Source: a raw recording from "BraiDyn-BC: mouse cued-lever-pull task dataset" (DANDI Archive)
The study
The dataset links wide-field calcium imaging of mouse dorsal cortex to behaviour over 15 sessions in which 25 water-restricted, head-fixed mice learned to pull a lever after a tone for water. The same mice were also imaged at rest and, under anaesthesia, during sensory stimulation.

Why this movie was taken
It is one of the resting-state recordings, made after the day 7 task with the animal satiated; nobody chose it for what it shows. Female mouse VG1-GC#53 (VGluT1-Cre::Ai162, 117 days old) is awake, with no tones or rewards and the lever free. GCaMP6s in excitatory neurons reports population calcium activity through the intact skull, not single cells. Left panel: blue-excited fluorescence, fixed contrast. Right panel: blue minus violet dF/F against each pixel's 25th percentile in this clip, -4.4% (black) to +30.9% (white); some blood-flow signal remains on vessels. Olfactory bulbs at top, visual cortex at bottom, left hemisphere on the left. 199 frames cover 0 to 59.4 s of the clip, about 0.3 s apart, each averaging 9 raw frames, so faster changes are blurred. No pulls or licks were detected; a load sensor logged body movement. Scale not recorded.

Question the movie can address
How does activity across the dorsal cortex vary over time and between areas and hemispheres at rest, and does it relate to body movement?

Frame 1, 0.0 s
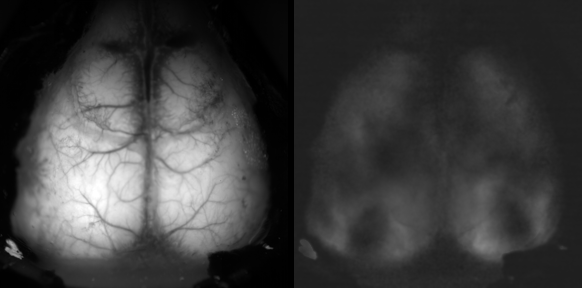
The mouse's dorsal cortex is in a quiet, modestly active state, with activity unevenly shared between areas but similarly arranged in the two hemispheres. Each hemisphere is a sheet of linked areas, from frontal and motor cortex behind the olfactory bulbs, through somatosensory cortex, to visual cortex at the back, with retrosplenial cortex along the posterior midline. Excitatory neurons let calcium in when they fire, and GCaMP6s reports their summed activity, including neuropil, smoothed over hundreds of milliseconds. In awake mice generally, thalamic and long-range cortical input, callosal connections and arousal coordinate such fluctuations, and movement often engages much of the cortex. This recording, with no task or reward, asks how that spontaneous activity varies and whether it follows body movement.

At this moment the signal is highest in posterior cortex medial and lateral to a darker patch in each hemisphere. The dark patches probably lie in primary visual cortex and the brighter surround in higher visual and neighbouring retrosplenial areas. Frontal-motor bands are weakly raised, while central, probably somatosensory, territory sits near its own low baseline. The right posteromedial focus is somewhat stronger than the left. One frame cannot show whether activity is rising or falling, or whether the animal is moving.

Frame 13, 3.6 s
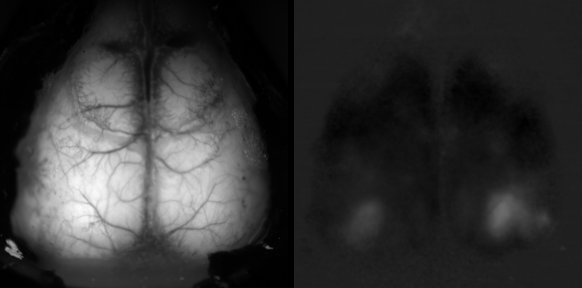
The cortex is cycling through distinct, mostly bilateral patterns in under a second each, rather than rising and falling as one sheet. Frontal-motor and anterolateral areas surge together in both hemispheres, to about 25% dF/F at 0.3 s. As they fade, activity is strongest in central, probably somatosensory, cortex, first on the right at 0.6–0.9 s and then on both sides by 1.8 s, while frontal cortex sinks below baseline. The left olfactory bulb is active from about 0.6 to 3.3 s, perhaps with sniffing. At 2.4–2.7 s left visual cortex is active while the right is below baseline, so the hemispheres can briefly part. After a weaker frontal surge at 3.0 s, frontal and lateral cortex has now dropped to low values while visual foci grow on both sides, earlier and more strongly on the right.

These foci lie in front of the patches that were dark at the start and hardly overlap them, so probable primary visual cortex seems to contain zones that act separately. Callosal and shared thalamic input probably pairs the hemispheres, with local drive adding asymmetry. The load sensor averaged about twice its session level over the first 2 s, so the frontal-to-central sequence probably accompanied a body movement with sensory feedback, although a 2-s average cannot order the two.

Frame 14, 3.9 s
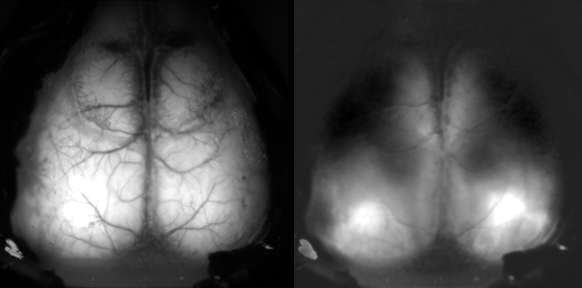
Visual cortex erupts into a strong bilateral event that recruits a wider posterior and midline network. The foci active at 3.6 s, in probable primary visual cortex, intensify within about 0.3 s to near the top of the dF/F range. The left one nearly catches up with the right, and raw fluorescence also jumps there, so this is not merely a subtraction effect. Surrounding, probably higher visual, cortex joins, along with retrosplenial cortex and a medial frontal strip, probably secondary motor and cingulate cortex.

Anterolateral cortex stays near its low, and central, probably somatosensory, patches lag, so this is not a uniform arousal wave. In mice, retrosplenial cortex is reciprocally connected with visual, cingulate and secondary motor cortex (PMC12014379), which could carry activity out from the early foci. Shared thalamic drive could also do it, and 0.3 s sampling cannot order the later areas. The trigger might be spontaneous, an eye movement or a change in visual input, none of which was recorded; the load sensor stayed near its session average over 2–4 s, so a large body movement is unlikely.

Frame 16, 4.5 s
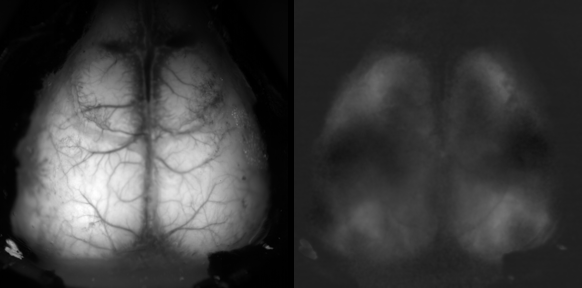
The posterior-midline event ends almost as abruptly as it began, and activity shifts toward anterolateral frontal cortex. By 4.2 s the probable primary visual foci have lost roughly half their signal, and the retrosplenial and medial frontal strips fade with them. GCaMP6s normally decays over hundreds of milliseconds, so excitatory firing probably fell sharply in a brief burst, perhaps curtailed by local inhibition or loss of thalamic drive. The raw fluorescence of the left focus falls too. At 4.5 s the remaining visual activity, stronger on the right, is only about as high as frontal activity.

Frontal activity broadens at 4.2 s, then is strongest along the anterolateral margins of both hemispheres at 4.5 s, in probable motor and orofacial cortex that was near its low at 3.9 s. Lateral, probably somatosensory, cortex behind it stays low. The load sensor shows little body movement over 4–6 s, and in other resting mice anterolateral frontal cortex fluctuates strongly without a discernible movement or stimulus (PMC10592480), so spontaneous switching between networks is the simpler reading; a small facial movement could still be missed. The frames cannot show whether activity spread from the medial strip or arose separately.

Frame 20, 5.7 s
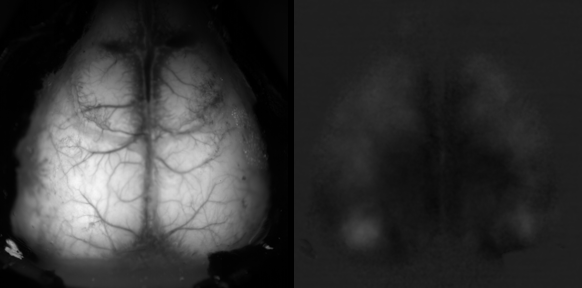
The cortex falls into a near-global lull, and then visual cortex restarts on its own. Anterolateral frontal cortex stays active on both sides through 5.1 s while posterior activity drains away, faster on the left. On the right, probable higher visual cortex stays raised around a low centre at 4.8 s. By 5.4 s the frontal surge has collapsed too, and the probable primary visual foci have sunk below their 25th-percentile baseline, most extensively on the left. At 5.7 s a compact focus returns there, with a weaker right partner, while midline and retrosplenial cortex stay low.

The areas that burst at 3.9 s thus become the most depressed, which suggests a refractory pause from inhibition, synaptic depression or withdrawn thalamic drive. Delayed blood-flow changes could deepen the dip, but recovery within about 0.3 s favours a mainly neuronal change. The restart again begins in probable primary visual cortex with the midline network still low, as at 3.6 s, so local or thalamic drive there is likely.

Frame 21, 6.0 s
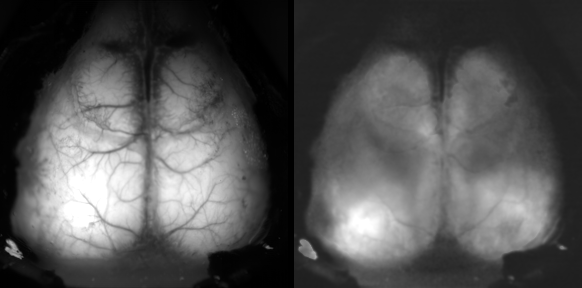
Visual cortex erupts again, and the restart at 5.7 s now proves to be the leading edge of a second posterior-midline event. The left focus, in probable primary visual cortex, climbs within about 0.3 s from weak activity to the top of the dF/F range. Its raw fluorescence also jumps, so excitatory neurons there probably fired in a strong, synchronous burst. Surrounding visual cortex, both retrosplenial strips and medial frontal cortex rise with it. Central, probably somatosensory, patches lag as at 3.9 s, but this event is broader: almost the whole dorsal cortex, anterolateral areas included, is above baseline. Light scatter may exaggerate the spread near the focus.

The left hemisphere now dominates. On the right, activity is strongest around a less active centre, so the two sides share an event without matching locally. Any refractory pause was evidently brief, and repetition about 2 s later suggests a recurring network pattern, triggered by thalamic, visual or arousal-related input that the frames do not reveal.

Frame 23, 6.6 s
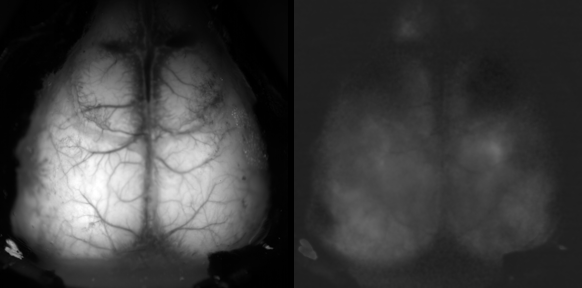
The second posterior-midline event collapses within about 0.6 s, but this time activity is left in central rather than frontal cortex. By 6.3 s the left probable primary visual focus has lost much of its signal, with raw fluorescence falling too, while the lagging central patches roughly hold, so the cortex briefly looks almost even. By 6.6 s frontal cortex is near or below baseline, lowest anterolaterally on the right. Modest visual activity survives on both sides, without the deep depression seen at 5.4 s.

A compact focus now stands out in right central, probably somatosensory, cortex, with a fainter left counterpart, and the left olfactory bulb becomes active. Central cortex and this bulb were also active near the start, so sniffing or a small body movement with sensory feedback is possible, as is spontaneous thalamocortical drive. The anterolateral surge after the first event is therefore not an obligatory sequel: similar bursts can hand over to different networks.

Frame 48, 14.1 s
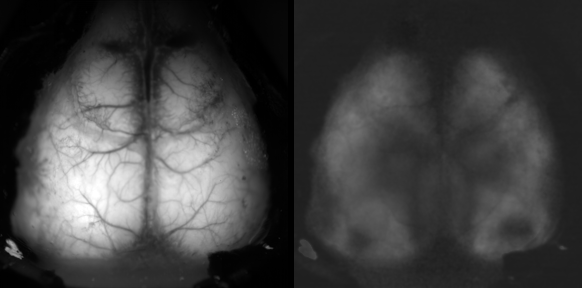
The cortex runs three more visual events, none of them alike, with its strongest frontal-anterolateral activation of this stretch set between the last two. It first sinks into a deep posterior trough at 7.5 s while anterolateral frontal cortex is weakly active. Compact foci in probable primary visual cortex reappear at 7.8 s, where cortex was dark at the start, and by 8.1–8.4 s they burst, stronger on the left, with retrosplenial and medial frontal cortex. A fourth event at 10.2 s is stronger on the right, reaches far along lateral posterior cortex and rings a weaker left centre. Central, probably somatosensory, patches stay low in both.

By 11.7 s visual cortex is below baseline, and anterolateral, probably motor and orofacial, cortex is strong on both sides from 12.0 to 13.5 s. A fifth visual event then interrupts it at 13.8 s, with only weak midline activity. By 14.1 s that has drained to a ring around dark probable primary visual centres, as at the start, with activity along the lateral margins.

Frontal activity hardly rises within 1.5 s of the 8.4 s burst, rises only late after that at 10.2 s and precedes the one at 13.8 s, so a posterior-to-frontal handover is no fixed sequence. The load sensor stays close to its session average throughout, which points to internally generated switching rather than body movement.

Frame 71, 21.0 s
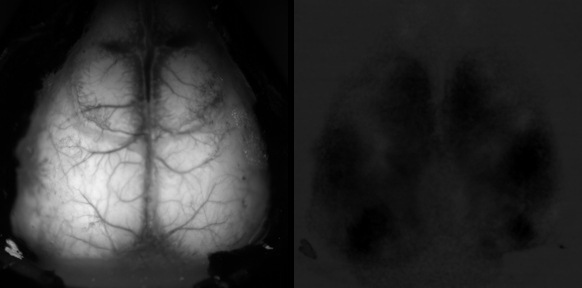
The cortex passes through a central, probably somatosensory, state, then two visual events in quick succession, and ends in its broadest trough so far. At 15.0–15.6 s central cortex is active, most strongly on the right, together with the left olfactory bulb, while frontal cortex falls below baseline; frontal cortex rejoins by 16.5 s. This is the third pairing of bulb and central cortex, but the load sensor is barely above its session average here, so sniffing or other fine facial movement explains it better than a body movement. By 17.4 s the pattern fades and left visual cortex is below baseline.

Visual cortex bursts at 18.3–18.6 s beside active anterolateral frontal cortex. The left then falls to baseline while the right stays raised, and both burst again at 19.8 s, stronger on the right, with a short midline strip. Anterolateral frontal cortex jumps at 20.1 s while visual cortex is still strong, so the two systems can be active together; central cortex stays near baseline through both bursts.

By 21.0 s nearly all of the cortex is below baseline, deepest in probable primary visual, lateral and medial frontal areas. Areas that burst and areas that were only modestly active sink together, so reduced arousal-related or thalamic drive, post-burst depression and residual blood-flow signal cannot be separated.

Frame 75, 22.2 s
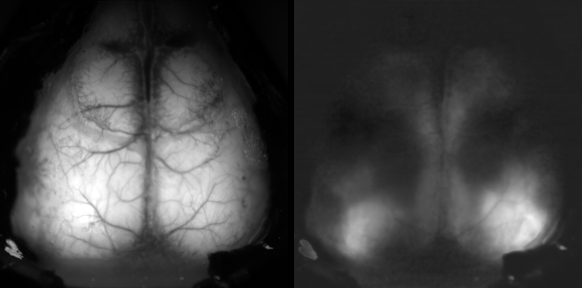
Visual cortex rebounds from the trough into another bilateral event, and this time one hemisphere clearly leads. Probable primary visual and lateral cortex sink slightly further at 21.3 s, when virtually the whole cortex is below baseline. By 21.6 s right visual cortex has jumped well above baseline, while the left is only a faint patch. The left follows at 21.9 s, and by 22.2 s both are strongly active, the right still more so, with left raw fluorescence also rising.

Right retrosplenial cortex is barely raised at 21.6 s; both retrosplenial and medial frontal strips emerge at 21.9 s, and frontal cortex broadens at 22.2 s. Central and lateral, probably somatosensory, cortex stays low. This favours recruitment from visual cortex toward the midline, though a shared input reaching areas at different strengths remains possible. Callosal conduction takes only tens of milliseconds, so the left's lag probably reflects slower local build-up or separate thalamic drive. The preceding depression evidently does not block firing; rebound from inhibition might even favour it.

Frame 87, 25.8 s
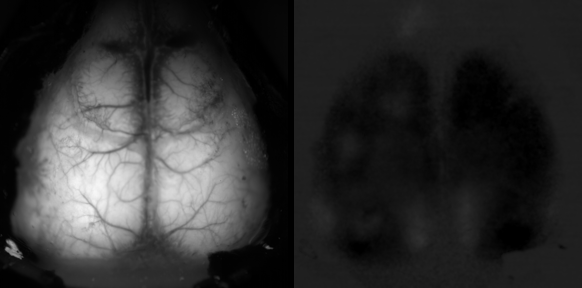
The cortex passes activity from visual to anterolateral frontal cortex, runs a broader visual event, then drops into another deep, near-global trough. By 22.8 s visual and midline activity has largely drained while anterolateral, probably motor and orofacial, cortex surges on both sides, then fades by 23.4 s. At 24.0–24.3 s visual, retrosplenial, medial frontal, frontal and lateral cortex are active together, with central, probably somatosensory, cortex lowest. By 24.6 s visual cortex has faded most, leaving frontal and lateral cortex no stronger than before. Frontal activity thus outlasts this burst rather than replacing it, and the bursts at 6.0, 8.4 and 13.8 s were not followed by a frontal surge either, so the handover seen at 22.8 s is one option among several.

By 25.2 s probable primary visual cortex is below baseline, and by 25.8 s most areas have joined it, with right frontal cortex lower than left and only the retrosplenial strips near baseline. The dip is comparable to those at 7.5 and 21.3 s. Such breadth suggests withdrawn thalamic or arousal-related drive, perhaps deepened by delayed blood-flow signal. The left olfactory bulb is faintly active without central cortex, so that pairing is not fixed.

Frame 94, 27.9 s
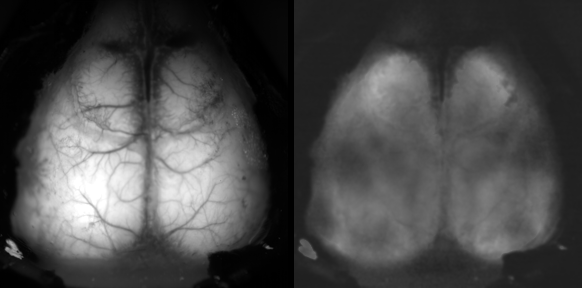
The cortex climbs out of the trough into its most even activation so far, this time with anterolateral frontal cortex leading. Recovery is lopsided at first: left frontal and visual areas lift by 26.1 s while the right stays depressed. A modest rise begins in frontal cortex at 26.4 s, spreads through most areas by 26.7 s and fades to near baseline at 27.0 s.

Anterolateral, probably motor and orofacial, cortex surges in both hemispheres at 27.3 s, and visual cortex follows at 27.6 s, with a low central, probably somatosensory, band still between them. By 27.9 s that band and the midline have joined, leaving only lateral patches lower, mainly on the left. Raw fluorescence over left posterior cortex rises too, so excitatory firing probably increased widely.

The order here is frontal before posterior, the reverse of 22.2–22.8 s. In awake mice, movement or arousal often recruits cortex this broadly. The load sensor is still near its session average over 26–28 s, so no large movement clearly precedes the activation, and the staggered onset argues against one uniform wave. Visual cortex is less active than in the earlier bursts, and mean cortical activity is below that at 6.0 s.

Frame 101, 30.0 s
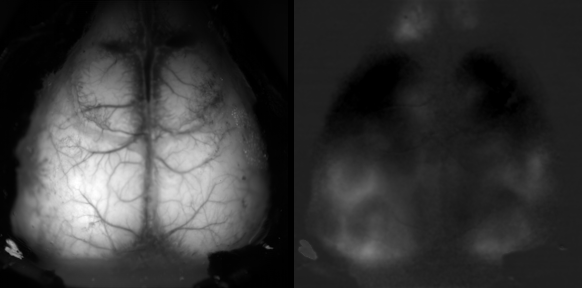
The cortex comes down from its broad activation in sequence, with activity retreating backward from frontal areas while the olfactory bulbs switch on. At 28.2 s activity is nearly even, strongest in left anterolateral cortex. By 28.5 s frontal cortex is fading and the remaining activity lies farther back along the lateral margins. At 28.8 s central, probably somatosensory, cortex stands out, especially on the right, and both sides partly ring lower lateral patches. By 30.0 s the central foci have faded too, leaving posterolateral cortex, perhaps at the somatosensory-parietal border, and the posterior visual margin.

Anterolateral frontal cortex, which led the activation, is now deepest below baseline on both sides. Local inhibition or lost thalamic drive could explain this, with delayed blood flow deepening it. The bulbs, left stronger, stay active from 28.5 s, again alongside central cortex at first. The load sensor averages 1.8 times its session level over 28–30 s, so a body movement with sensory feedback, and perhaps sniffing, probably accompanies this state. The backward shift takes over a second, much slower than direct axonal conduction, suggesting successive recruitment or staggered decay.

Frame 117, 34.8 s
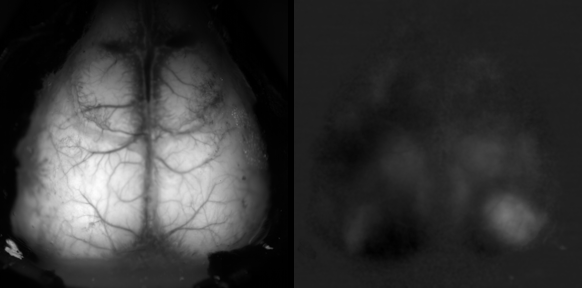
The cortex moves from a central, bulb-linked state into repeated frontal activation, then restarts visual activity mainly in one hemisphere. At 30.9 s central, probably somatosensory, cortex is active on both sides while the left olfactory bulb stays on. Both persist at 31.5 s beside low frontal and lateral patches, although the load sensor is back at its session average over 30–32 s; sniffing or lingering sensory drive fits better than continued body movement. Anterolateral, probably motor and orofacial, cortex then surges on both sides at 32.1, 33.0 and 33.9 s, with broader, more even activity at 33.3 s and visual cortex far below baseline at the last surge.

No strong visual burst comes beforehand, so withdrawn thalamic drive or inhibition explains that depression better than local exhaustion. Right visual cortex begins to recover at 34.5 s and has clearly rebounded at 34.8 s, while the left has only a weak lateral strip beside a depressed area. Callosal coupling therefore does not force matched activity, and separate local or thalamic drive is likely.

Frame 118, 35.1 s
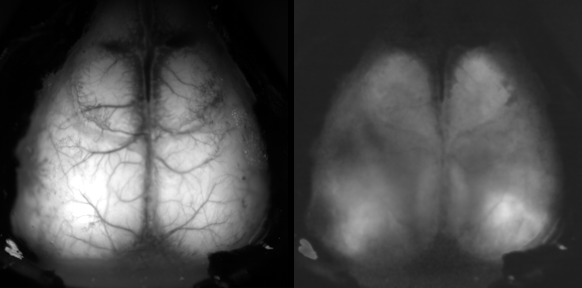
Right visual cortex, which restarted first, is now the strongest site in a near-global activation that the left hemisphere joins within about 0.3 s. Left visual activity peaks around the lateral strip that was faint at 34.8 s, while the depressed cortex medial to it recovers less. Frontal and retrosplenial cortex rise on both sides, the right frontal area slightly more. A left lateral patch, probably somatosensory, stays lowest, and the central patches that were slightly raised are now weaker than their surroundings.

Raw fluorescence over left posterior cortex also jumps, supporting widespread excitatory firing. Non-cortical edges brighten too, so scattered light or an illumination change may inflate the uniform part, but not the regional pattern.

As at 21.6 s, right visual cortex led, so local recurrent activity there may have recruited its partners. The near-simultaneous frontal rise better fits shared thalamic or arousal-related input. The load sensor averages 1.9 times its session level over 34–36 s, so body movement probably contributes, although that average cannot tell whether it came before or after the activation.

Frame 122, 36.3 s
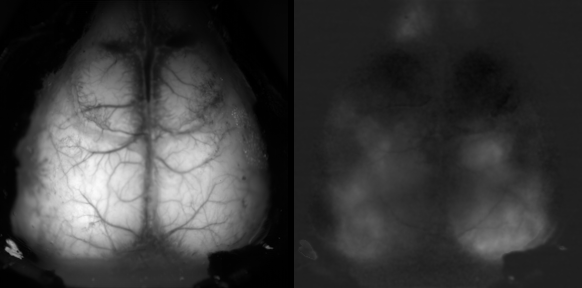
The cortex ends its near-global activation the way it ended the one at 27.9 s: frontal areas shut down while central cortex and the olfactory bulbs take over. Activation first broadens by 35.4 s, filling in central and left lateral patches, then fades more evenly at 35.7 s. By then a compact right central focus, probably somatosensory, stands out as its neighbours fall, and the left bulb is switching on.

Frontal cortex is back at baseline by 36.0 s and below it on both sides by 36.3 s, while midline signal drains away. Right visual cortex, which led the event, remains most active, with weaker left posterolateral activity.

The bulb's rise against the cortical decline argues against a purely global signal change, though a fading non-cortical edge suggests scattered light exaggerates the drop. As at 28–30 s, this order falls in a period of raised load-sensor signal, here 34–36 s, which strengthens a link with body movement and sensory feedback, perhaps with sniffing. Frontal inhibition or lost thalamic drive could produce the shutdown.

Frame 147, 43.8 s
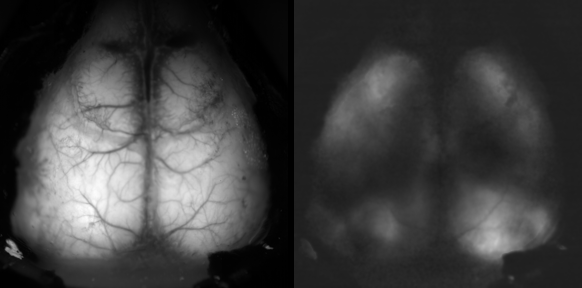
Visual cortex dominates this stretch, bursting repeatedly with a changing set of partners and, at the end, mainly on the right. Both visual areas burst at 37.8 s with little midline activity, while medial frontal cortex is near baseline. Medial frontal strips join at 38.7 s, and at 39.0 s visual cortex reaches near the top of the range on both sides with retrosplenial and medial frontal cortex. By 40.2 s the visual foci, especially the left, have faded while retrosplenial strips are raised. At 40.5 s frontal, midline and right visual cortex activate together. The midline areas can therefore lag or outlast visual cortex, suggesting partly separate drive.

After a lull at 41.4 s, visual cortex restarts on both sides at 41.7 s and peaks at 42.3–42.9 s beside depressed anterolateral cortex. The left then fades while the right stays high, to 30% against 12% at 42.9 s, the clearest split between hemispheres so far. By 43.8 s anterolateral, probably motor and orofacial, cortex is strong on both sides, and right visual activity persists.

Vessel edges look embossed at 39.0 and 42.6 s, as if the brain shifted slightly. The load sensor stays at its session average, so body movement is not supported as the cause of these bursts.

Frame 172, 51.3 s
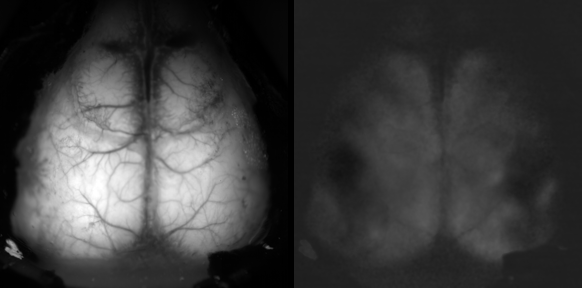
The cortex now swings between broad activation and frontal-lateral depression, without a sniffing-like state in between. Visual, frontal and lateral areas activate together at 44.7–45.0 s, with central, probably somatosensory, cortex lowest and right visual activity ringing a weaker centre. By 46.2 s frontal and lateral cortex is far below baseline in both hemispheres, and only weak visual activity survives. Visual cortex flares again at 46.8 s, about twice as strongly on the right, and paired posteromedial foci, probably retrosplenial and adjoining medial visual cortex, stand out at 47.4 s beside active posterolateral margins. At 48.0–48.6 s central foci appear on both sides, first on the right, beside depressed lateral cortex and without the olfactory bulb.

A second broad activation at 48.9 s, strongest in visual cortex, gives way to a widespread trough at 50.1–50.4 s, deepest laterally. By 51.3 s medial and central cortex has recovered modestly and evenly, leaving lateral patches low.

Shared thalamic or arousal-related drive could rise and withdraw this widely, though non-cortical edges vary too, so scattered light may exaggerate the swings. Neither activation is followed by a central-bulb state, and the load sensor stays at or just below its session average. Broad activation can thus occur without detectable body movement, and the bulb-central state is not its automatic sequel.

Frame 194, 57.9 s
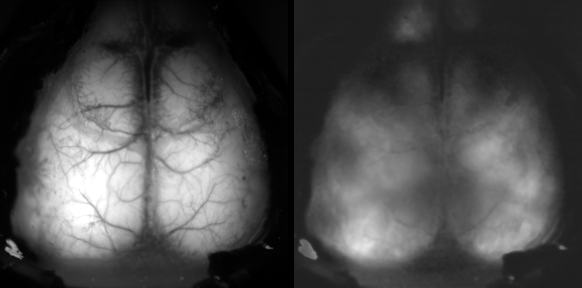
The cortex runs one more posterior-midline event, then a mainly midline one, and enters a broad activation that ends with frontal shutdown and an active olfactory bulb. From weak lateral and visual activity at 52.5 s, both visual areas burst by 53.4 s with retrosplenial and medial frontal strips, while central, probably somatosensory, cortex is low. By 54.6 s most posterior cortex is below baseline beside paired frontal foci. At 55.2 s retrosplenial and medial frontal cortex become the most active areas while visual cortex is only slightly raised, so the midline network can also act without a visual burst. Frontal-lateral activity strengthens by 55.8 s, with probable primary visual cortex depressed again.

Activity is widespread at 56.7 s, when the left bulb is already on. Right visual cortex leads at 56.7–57.0 s and the left overtakes it at 57.3 s. By 57.9 s anterolateral frontal cortex is near baseline while central cortex, strongest on the right, and visual cortex, strongest on the left, are active around weaker retrosplenial cortex. This is the strongest central-bulb state so far, yet the load sensor averages only 1.0 over 56–58 s. Body movement large enough to load the sensor is thus not required; sniffing, whisking or arousal could drive it, none of which was recorded. Scattered light may inflate the broad rise, but not the frontal drop.

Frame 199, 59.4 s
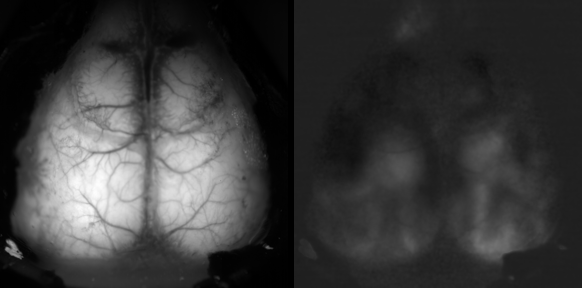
The cortex winds down from its last broad activation over about 1.5 s, shrinking to paired central foci and a visual surround. Left visual cortex fades first, losing its lead by 58.5 s, while right central and lateral cortex hold through 58.2 s and decline more slowly. Earlier visual bursts lost much of their signal within 0.3–0.6 s, so excitatory firing here probably tapers rather than stopping abruptly.

Below-baseline signal extends from frontal cortex into left lateral, probably somatosensory, cortex by 59.1 s, and the left olfactory bulb fades after 58.8 s. Central foci outlast both, which could reflect lingering sensory or thalamic drive, for instance after sniffing or whisking. The load sensor averages only 0.8 of its session level over 58–60 s, so a body movement is not supported. Delayed blood flow may deepen the depression.

By 59.4 s a narrow strip medial to right probable primary visual cortex stands out against a dark centre, with a fainter left counterpart. The right centre lies close to the patch that was dark at the start, so higher visual areas are again active without that neighbour, and this arrangement recurs.

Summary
Excitatory neurons in the mouse's dorsal cortex form linked areas that, even at rest, switch between recurring, mostly bilateral patterns, often within 0.3–0.6 s. In the commonest, visual cortex bursts, about twenty times in the minute, often with retrosplenial and medial frontal cortex (3.9, 6.0, 8.4, 10.2, 22.2, 39.0, 42.6, 53.4 s). Anterolateral frontal, probably motor and orofacial, cortex surges separately. It follows some bursts (4.8, 22.8, 43.8 s) but no more often than expected by chance. Nearly all areas sink below baseline at 21.3 and 25.8 s. Broad activations at 27.9 and 35.1–35.4 s end with frontal depression and active central, probably somatosensory, cortex and olfactory bulb. The strongest such central-bulb state, around 57.9–58.5 s, starts before frontal cortex falls below baseline.

In mice generally, callosal, cortico-cortical and thalamic connections and arousal coordinate such activity; which of them acted here is unknown. Raw fluorescence rose with several bursts, so they are not subtraction artefacts. Blood flow may deepen troughs, and scattered light may inflate global swings.

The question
The movie answers the first half clearly at about 0.3 s resolution. Activity varies strongly, from below baseline almost everywhere at 21.3 s to near-global activation at 6.0 and 35.4 s. Areas combine differently: visual and midline cortex at 39.0 s, midline with little visual activity at 55.2 s, central cortex and bulb at 15.3 s. The hemispheres are strongly coupled (correlations of about 0.9 or more for most paired areas) but can part: the left visual focus dominated at 6.0 s, the right led at 21.6 and 34.8 s and was more than twice as active at 42.9 s.

Body movement explains little of this. In the load sensor's 2-s averages, mean cortical activity is unrelated to load, and visual bursts and deep troughs occur at average load. Only the olfactory bulb shows a weak relation (rank correlation 0.40, not corrected for testing many areas). The three largest load rises (0–2, 28–30, 34–36 s) all coincide with central-bulb activity, but the states at 15–17 and 57–59 s occur without a clear rise. In this mouse's task recording, where it pulls and licks, central and frontal activity follow load closely (about 0.8), so the weak link here probably reflects how little it moved. Two-second averages cannot order movement and activity. Area names are inferred from position.

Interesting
1. Probable primary visual cortex is not uniform. The patch that is a dark centre within active neighbours at 0.0 and 14.1 s holds the focus on the left at 5.7 and 7.8 s, whereas the 3.6–3.9 s burst peaks in front of it. Different retinotopic, thalamic or feedback drive could explain this. I am confident of the pattern, less so of the borders, which widefield scatter blurs over millimetres (PMC7647397). Retinotopic mapping, eye tracking and dark recordings would test it.

2. Visual cortex can start on one side, with its partner following about 0.3 s later (21.6–21.9, 34.8–35.1 s), and can stay active on one side (42.9–43.2 s). Local build-up may therefore matter beyond callosal coupling. I am moderately sure, from few events. Lag analysis of the unaveraged frames, then callosal silencing, would test it.

3. The left olfactory bulb follows central cortex by about 0.3–0.6 s (correlation near 0.7), which suggests a shared sniffing or orofacial state. Some of these episodes match load rises and others do not, so the cause is still a guess. Respiration and whisker records would test it.

4. Anterolateral frontal surges recur with little load-sensor signal. In other resting mice this region fluctuates most when arousal is low, without discernible movement or stimulus (PMC10592480), so low arousal in this satiated animal is a plausible reading; pupil recordings would test it.

